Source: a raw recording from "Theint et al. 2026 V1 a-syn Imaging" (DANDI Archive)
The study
Thy1-jRGECO1a mice were injected in primary visual cortex (V1) with alpha-synuclein pre-formed fibrils, which seed aggregates, or a control solution, then imaged awake through a cranial window over the following months, to ask how cortical alpha-synuclein pathology affects spontaneous and visually evoked activity.

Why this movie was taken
It is one of many recordings, not chosen for what it shows, and may be uneventful. An awake, head-fixed mouse views gratings 5 months after injection; the file does not say which injection it got. Two-photon imaging of upper-layer V1; the red calcium indicator jRGECO1a (shown in gray) brightens in neurons and their processes when they fire. It does not report aggregates. Left: fluorescence, fixed contrast. Right: dF/F of the same field against each pixel's 30th percentile in this clip, 0% black to +98% white; faint flickering grain is photon noise. By protocol, gratings in one of 8 directions were shown to the opposite eye for 1 s, then 3 s of gray screen; onset times and directions are not in the file. 150 frames, 0.4 s apart (4 raw frames averaged, 10 Hz), 0 to 59.6 s, an excerpt of 1500 raw frames. Pixels 1.1 µm. Rigidly aligned; motion in depth remains; bleaching not corrected.

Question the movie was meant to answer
Which neurons or processes change in fluorescence while gratings are shown, when, how strongly, and do any do so repeatedly or together?

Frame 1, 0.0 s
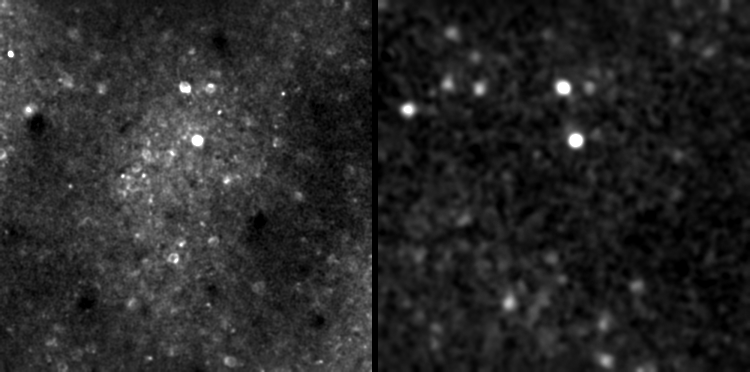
Excitatory neurons in upper-layer V1, most of them pyramidal cells in Thy1 lines, carry jRGECO1a here. Spikes open voltage-gated calcium channels, calcium binds the sensor, and fluorescence rises quickly, then falls as calcium is pumped out; in Thy1-jRGECO1a mice the somatic half-decay after a grating response is only about 0.1 to 0.2 s [PMC6181368], so a signal lasting longer implies continued firing. Several somata appear as rings because the indicator is largely excluded from the nucleus, and the haze between them is neuropil, the mesh of dendrites and axons. The dark round gaps are probably blood vessels. Mouse V1 neurons typically prefer particular grating directions, so each stimulus should recruit a sparse subset. The experiment asks whether alpha-synuclein pathology, if this animal was seeded, alters that recruitment; aggregates themselves are invisible here.

The network is already active as the clip opens. Three somata are near or beyond the top of the dF/F scale: two neighbours in the upper middle and one beside a dark gap at the upper left. About half a dozen others are moderately raised, by roughly 50 to 75%, and the neuropil is diffusely raised by about 14%. A grating response or spontaneous firing could explain this, and one frame cannot separate them. Some tiny bright puncta show no dF/F rise; they may be lysosomal indicator deposits, which these mice accumulate [PMC6181368].

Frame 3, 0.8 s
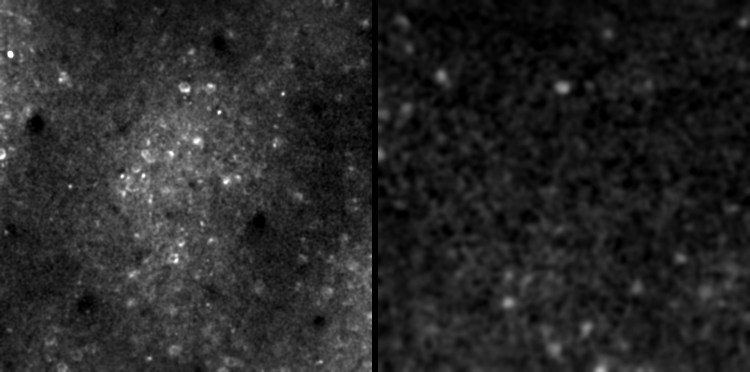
The cells active at the opening stop firing or slow down, and their calcium clears. The lower of the two brightest upper-middle neurons falls from beyond the scale to a modest rise at 0.4 s, then to near baseline at 0.8 s. The cell beside the upper-left gap fades over the same period. The upper bright neuron falls more slowly and is still raised, perhaps because it fired further spikes or began with a larger load; the clipped scale hides its peak.

The neurons are not simply decaying in step: the right-hand neighbour of that upper cell brightens at 0.4 s while the others dim, then drops sharply by 0.8 s, so it probably fired slightly later. Such staggering could occur within one grating response or between independent spontaneous bursts. Meanwhile the lower-field neuropil gains signal, from about 12% above baseline at 0.4 s to 18% at 0.8 s, and a bottom-edge cell rises with it. The tiny inert puncta keep their brightness, so this is probably rising calcium in many dendrites and axons rather than a depth shift, and it could be a visual response.

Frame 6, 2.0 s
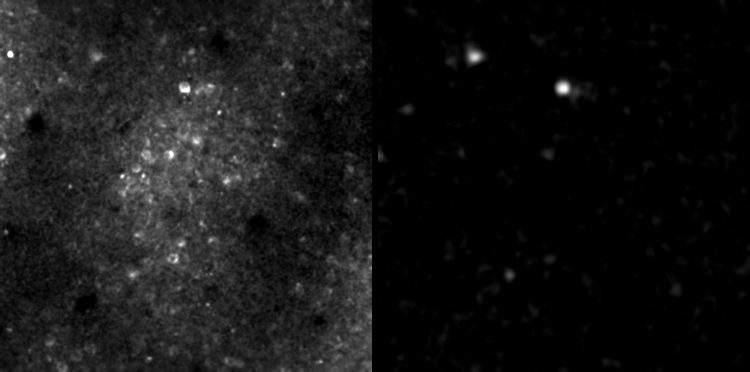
A new burst of firing recruits a small, scattered set of neurons. The upper-middle neuron that stayed raised longest had nearly cleared its calcium by 1.2 s, then fires again and exceeds the dF/F scale at 1.6 s, making it the first clear repeat responder. A soma farther left, near baseline until then, rises just as steeply in the same step. Weaker rises accompany them in a central cell and in the cell beside the upper-left gap, also active at the opening.

This near-synchrony, within the 0.4 s sampling, suggests shared input, visual or state-related, but two events under 2 s apart cannot both be onset responses to gratings starting every 4 s. Different cells near the right and bottom edges were brighter at 1.2 s and had faded by 1.6 s.

The neuropil runs the other way. Its lower-field signal falls from 18% above baseline at 0.8 s to just below baseline at 2.0 s, and the rest of the field follows, while the two leading somata stay strong. The small inert puncta do not dim, as they would if the tissue had left the focal plane, so the drop more likely reflects a fall in activity across the many processes that make up the neuropil.

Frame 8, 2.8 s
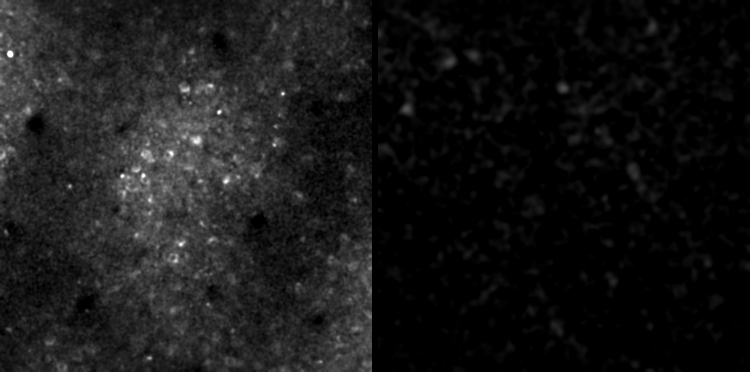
The burst ends without recruiting another strong responder, and calcium clears from both leading neurons. The left soma loses most of its signal by 2.4 s, while the upper-middle repeat responder is still clearly raised then and falls to a weak residue only at 2.8 s. This neuron also outlasted its neighbours after the opening event, so it probably fires longer bursts or starts with a larger calcium load; slower extrusion is possible but cannot be separated here. The cell beside the upper-left gap keeps a weak elevation throughout, which might reflect low-rate firing.

The neuropil stays quiet, within about 4% of its baseline in both halves of the field at 2.4 and 2.8 s, well below its level at 0.8 s. The fall at 2.0 s was therefore not a single-frame disturbance but the start of a lull lasting at least 0.8 s. The faint patches scattered across the field are mostly near noise level, so both somata and processes are at a low ebb.

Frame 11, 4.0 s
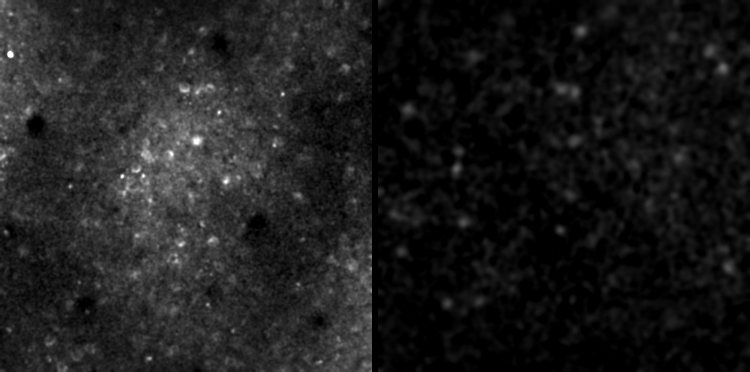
Upper-layer neurons fire in brief, staggered turns rather than as one population response. At 3.2 s, separate somata rise right of centre, lower right of centre, between the repeat responder and its right-hand neighbour, and at the upper left. The last is the left soma that led the 1.6 s burst with the repeat responder, so this pair is active together a second time. The repeat responder is only weakly raised at 3.2 s but peaks at 3.6 s, below its earlier off-scale level. This third event comes about 2 s after the second, too soon for both to be onset responses to gratings 4 s apart, so spontaneous or state-driven firing probably contributes.

The left soma stays active through 3.6 s, whereas the right-of-centre cell is lost within one frame. The small cell beside the repeat responder also drops out at 3.6 s and weakly returns at 4.0 s, so adjacent cells need not fire together.

By 4.0 s the stronger signals have faded, and weak rises in upper-right cells and one near the top are the main newcomers. The neuropil is only 5 to 7% above baseline, with no broad visual response evident.

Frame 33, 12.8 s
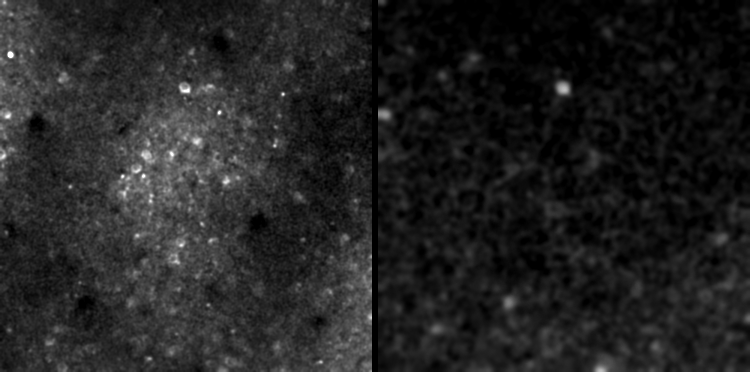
A population rhythm now emerges beneath the sparse somatic firing. The lower-field neuropil brightens to 13 to 16% above baseline at 4.8, 8.8 and 12.8 s, as it had at 0.8 s, and after the first two of these falls below baseline within about 0.8 s. The 4 s spacing matches the grating cycle. Inert puncta hold their brightness throughout, which argues against a depth shift, so the processes are probably responding to each grating, although a movement or arousal response locked to it is possible. In mouse V1, neuropil responses to gratings are more reliable than those of nearby somata [PMC5519560], which fits this picture. Bottom-edge cells join at 8.8 and 12.8 s.

Somata vary more. At 4.8 s the lower of the two opening neurons and a lower-middle cell both fire strongly; the former fires again at 6.4 s and 7.2 s, keeping its signal up until about 8.4 s, so its long signal reflects repeated spiking. The soma lower right of centre reaches its strongest signal at 10.8 s, fades, and rises again at 12.0 s while the neuropil is low. By 12.8 s the upper repeat responder fires strongly again with a left-edge cell, a right-edge cell is already fading, and the lower soma left of the midline, bright at the opening, rises once more.

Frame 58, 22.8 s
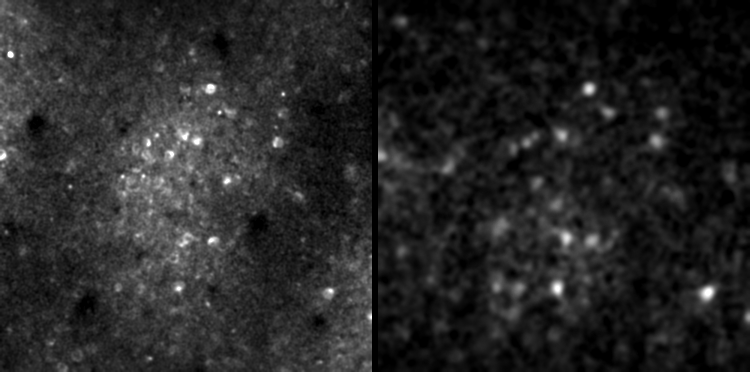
Upper-layer neurons enter the most active stretch so far, still handing activity from one small set to the next. The repeat responder and its lower neighbour fire together at 14.0 to 14.4 s, the soma lower right of centre at 15.2 s and a central soma at 16.0 s. At 18.4 s about eighteen cells, many in the lower field, rise at once with lower-field neuropil at 24%. A lower-middle soma exceeds the scale at 18.8 s, and at 19.2 s the lower neighbour surges again with the repeat responder.

From 20.0 to 21.2 s the lower-field neuropil holds at 22 to 27%, its largest rise. The weak rise at 16.8 s and part of this one keep the 4 s cadence, but 18.4 s falls outside it and the long plateau outlasts it, so spontaneous or arousal-related drive probably adds to visual drive. Inert puncta keep their brightness until 21.2 s; they dim by about a tenth at 21.6 to 22.0 s, when a slight depth shift is possible.

A central soma fires from 20.4 to 21.6 s, and a lower-right soma at 20.8 s and again at 22.4 to 22.8 s. A beaded row about 35 µm long, probably a dendrite, stays raised from 20.4 s, clearest at 21.6 to 22.0 s. By 22.8 s the repeat responder's right-hand neighbour is strongly active while the repeat responder is not, and about a dozen cells are raised together.

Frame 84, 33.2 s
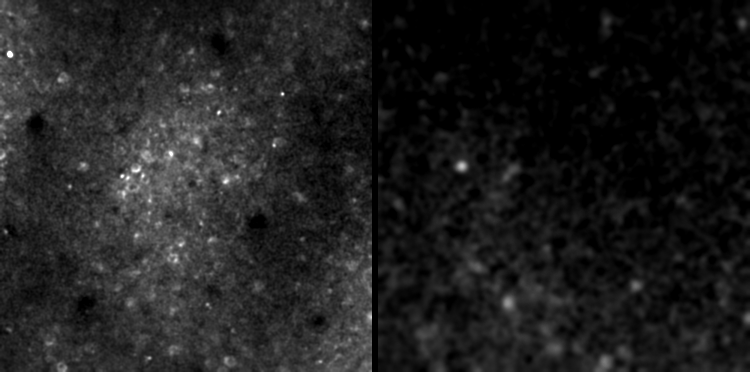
The active stretch runs on until about 28.8 s before the network quiets. At 23.2 s about fifteen cells are raised, led by a lower-middle soma, and the lower-right soma fires again from 24.0 to 24.8 s. At 24.8 s the lower-field neuropil rises to 22%, on the 4 s cadence, then the whole field drops 4 to 5% below baseline from 25.6 to 26.4 s. Inert puncta keep their brightness through that drop, so it is more likely a shared lull in the processes, perhaps suppression after a strong response, than a depth shift. Firing then returns: a right-of-centre soma stays near the top of the scale from 27.2 to 28.0 s, the repeat responder's right-hand neighbour fires at 27.6 to 28.0 s, and a bottom-edge cell at 28.4 s.

From 29.2 to 32 s few somata respond, with one lower-left soma at 30.0 s the clear exception. Nearly the whole field lies below baseline at 31.2 s, again with puncta unchanged.

Neuropil activity returns on schedule at 32.8 s, when the lower field reaches 18% and the lower soma left of the midline fires strongly, as it had more weakly at 12.8 s. A soma near the bottom peaks just before, at 32.4 s, and a left soma is raised at 32.8 to 33.2 s. Two overlapping somata right of the lower middle take turns at 32.0 and 32.8 s.

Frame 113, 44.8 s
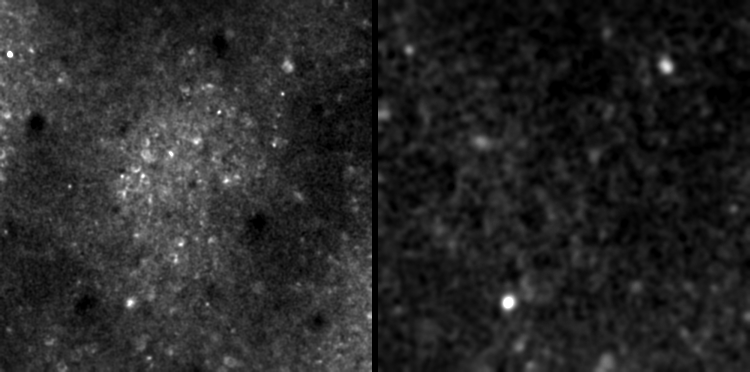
Sparse firing continues, and the neuropil keeps its 4 s beat. Lower-field neuropil rises at 36.8 s (11%), 40.8 s (16%) and 44.8 s (16%), each time on the same phase as before, with inert puncta unchanged. This regularity favours a response to each grating, or movement or arousal locked to it.

Most somata fire off this beat. The lower-left soma that fired at 30.0 s fires again, more strongly, at 34.0 to 34.4 s; an upper-right soma stays high from 34.4 to 35.2 s, followed by the repeat responder's right-hand neighbour at 35.2 to 36.0 s. At 42.8 s the repeat responder itself exceeds the scale together with a soma near the bottom, while its lower neighbour rises moderately. Both leaders are still raised at 43.2 s, when several central cells join, and most of this signal is gone by 44.0 s.

The lower soma left of the midline is different. It is raised at 36.8 s and exceeds the dF/F scale at 44.8 s with an upper-right soma, adding to its earlier rises at 12.8 and 32.8 s on the same phase. Weaker rises at 38.8 and 42.4 to 42.8 s fall outside it. Unequal strength from cycle to cycle is what direction tuning would give, but chance and changing state could also produce it.

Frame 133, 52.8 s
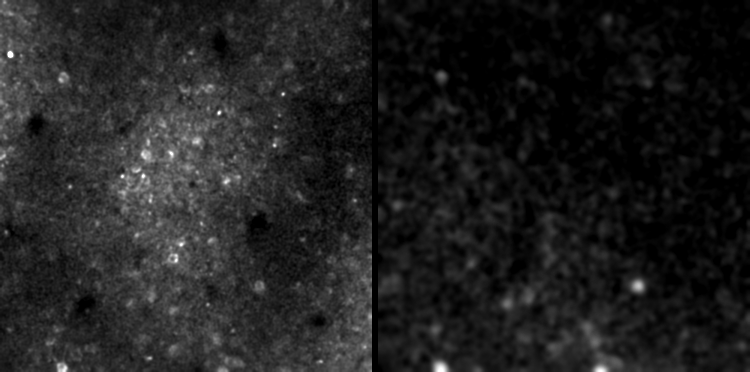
The network stays sparsely active, with firing passing among small groups while the neuropil follows its 4 s beat. The lower soma left of the midline stays off-scale at 45.2 s and has lost most of its signal by 45.6 s. The whole field then sinks to its lowest level of the clip so far, 7% below baseline at 46.0 s. Inert puncta keep their brightness, so this is probably a shared lull in the processes after a strong response, as after 24.8 s, rather than a depth shift.

A soma near the bottom fires at 46.8 s as activity returns. Lower-field neuropil rises to 12 to 13% at 48.8 and 52.8 s, on the same phase as before. The lower soma left of the midline is weakly raised both times. A bottom-edge cell is much stronger, rising at 48.8 s to the top of the scale at 49.2 s and again at 52.8 s with a second bottom-edge cell, so local somata share the beat.

Between these, the lower neighbour of the upper-middle repeat responder rises at 49.6 s, scattered upper cells at 50.4 to 50.8 s, and another bottom-edge soma strongly at 51.6 to 52.0 s. The lower-right signal present from 52.0 to 52.8 s passes between two overlapping somata about 6 µm apart, one active first and the other by 52.8 s, so it is probably a handover rather than one sustained bout.

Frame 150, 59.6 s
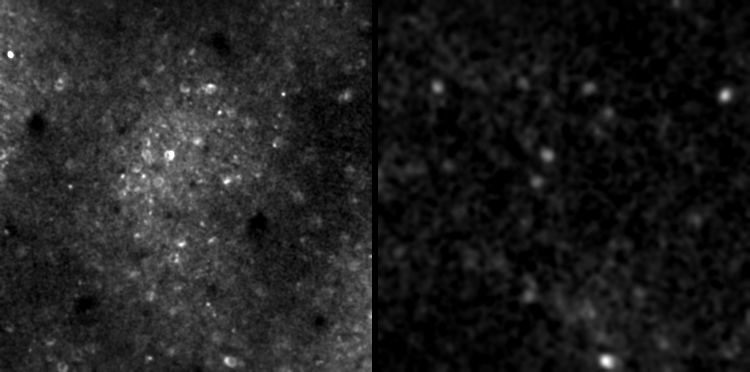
The network ends as it began, with small groups of neurons firing in staggered turns over a rhythmic neuropil signal. The bottom-edge cells stay raised to 53.6 s, and the lower-right pair has cleared its calcium by 55.6 s. The left soma of the 1.6 s burst fires again at 53.6 to 54.0 s. Lower-field neuropil rises from 56.8 s (12%) to 57.6 s (17%), starting on the 4 s phase but peaking late, and bottom-edge cells brighten with it.

The strongest event belongs to the repeat responder and its right-hand neighbour. The left cell peaks at 58.0 s, the right at 58.4 s as the left fades, and both are nearly cleared by 59.2 s. A depth shift should not brighten two adjacent somata in sequence so steeply, so these are probably separate spike bursts, perhaps with shared input. The right cell had also risen alone at 56.0 s while the whole field dipped. A central soma then fires and stays raised from 59.2 to 59.6 s, when an upper-right cell joins.

Across the minute, the lower-field neuropil rose at the same phase in all fifteen 4 s cycles, by 3 to 21% over the later part of the cycle. A minority of somata shared that timing, while the strongest upper-middle cells fired largely off it. The grating cycle probably drives this rhythm, but without onset times, directions or injection identity, neither tuning nor pathology can be inferred.

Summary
Upper-layer V1 showed two kinds of activity. Excitatory somata fired sparsely in small, changing groups: the opening set faded by 0.8 s, a partly different set fired at 1.6 s, activity was densest from 18.4 to about 28.8 s (up to about eighteen cells at once), few cells fired from 29.2 to 32 s, a strong two-cell burst came at 44.8 s, and an upper-middle pair fired in sequence at 58.0 to 58.4 s. Beneath this, the neuropil rose about every 4 s, near 0.8, 4.8, 8.8 s and onward, most strongly in the lower field, and often fell below baseline about a second later. Small inert puncta kept their brightness through these rises and dips, so they were probably calcium changes in many processes, not depth shifts; only 21.6 to 22.0 s hints at a slight shift. A beaded process, probably a dendrite, was active from 20.4 to about 23.2 s.

The kymograph neuron, the lower of the two brightest opening cells, fired strongly at 0.0, 4.8, 6.4 to 7.2, 14.4 and 19.2 to 20.0 s, and moderately afterwards.

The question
The movie largely answers when, where and roughly how strongly. Somatic rises range from barely above noise to beyond the +98% scale (for example 0.0, 1.6, 18.8, 44.8 s), where peaks cannot be measured. Repeat responders include the upper-middle cell (0.0, 1.6, 3.6, 12.8, 14.4, 19.2, 42.8, 58.0 s), its right-hand and lower neighbours, and the lower soma left of the midline. Some rise together, but partners change. The shared event is the neuropil response: in all fifteen 4 s cycles the lower field stood 3 to 21% higher at this phase than later in the cycle, beyond chance (p < 0.001, shuffling within cycles). About a tenth of active spots were locked to 4 s, against almost none at neighbouring periods. Gratings probably drive it, directly or through locked movement or arousal. Without onset times, directions or injection identity, tuning and pathology stay open.

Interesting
1. The neuropil keeps the 4 s beat better than most somata. Two other animals viewing gratings show a 4 s rhythm and two black-screen clips do not, but another grating session in this mouse shows no clear one. High confidence in the rhythm, moderate in visual drive. The lower-field bias could be retinotopic. Test: align to stimulus times, add running and pupil records, and map retinotopy.

2. The lower soma left of the midline is locked to this beat, raised above its surroundings in ten of fifteen cycles, but with very unequal strength (off-scale at 44.8 s, weak at 52.8 s). Direction tuning could explain that; rises at 38.8 and 42.4 s fall outside it. Test: sort its responses by direction.

3. The largest field-wide lulls, at 25.6 to 26.4 and 45.6 to 46.4 s, each followed a strong on-beat rise (24.8 and 44.8 s). Suppression after a response or a change in arousal could cause them; two cases give low confidence. Test: compare lull depth with response size over the full recording, with behaviour.

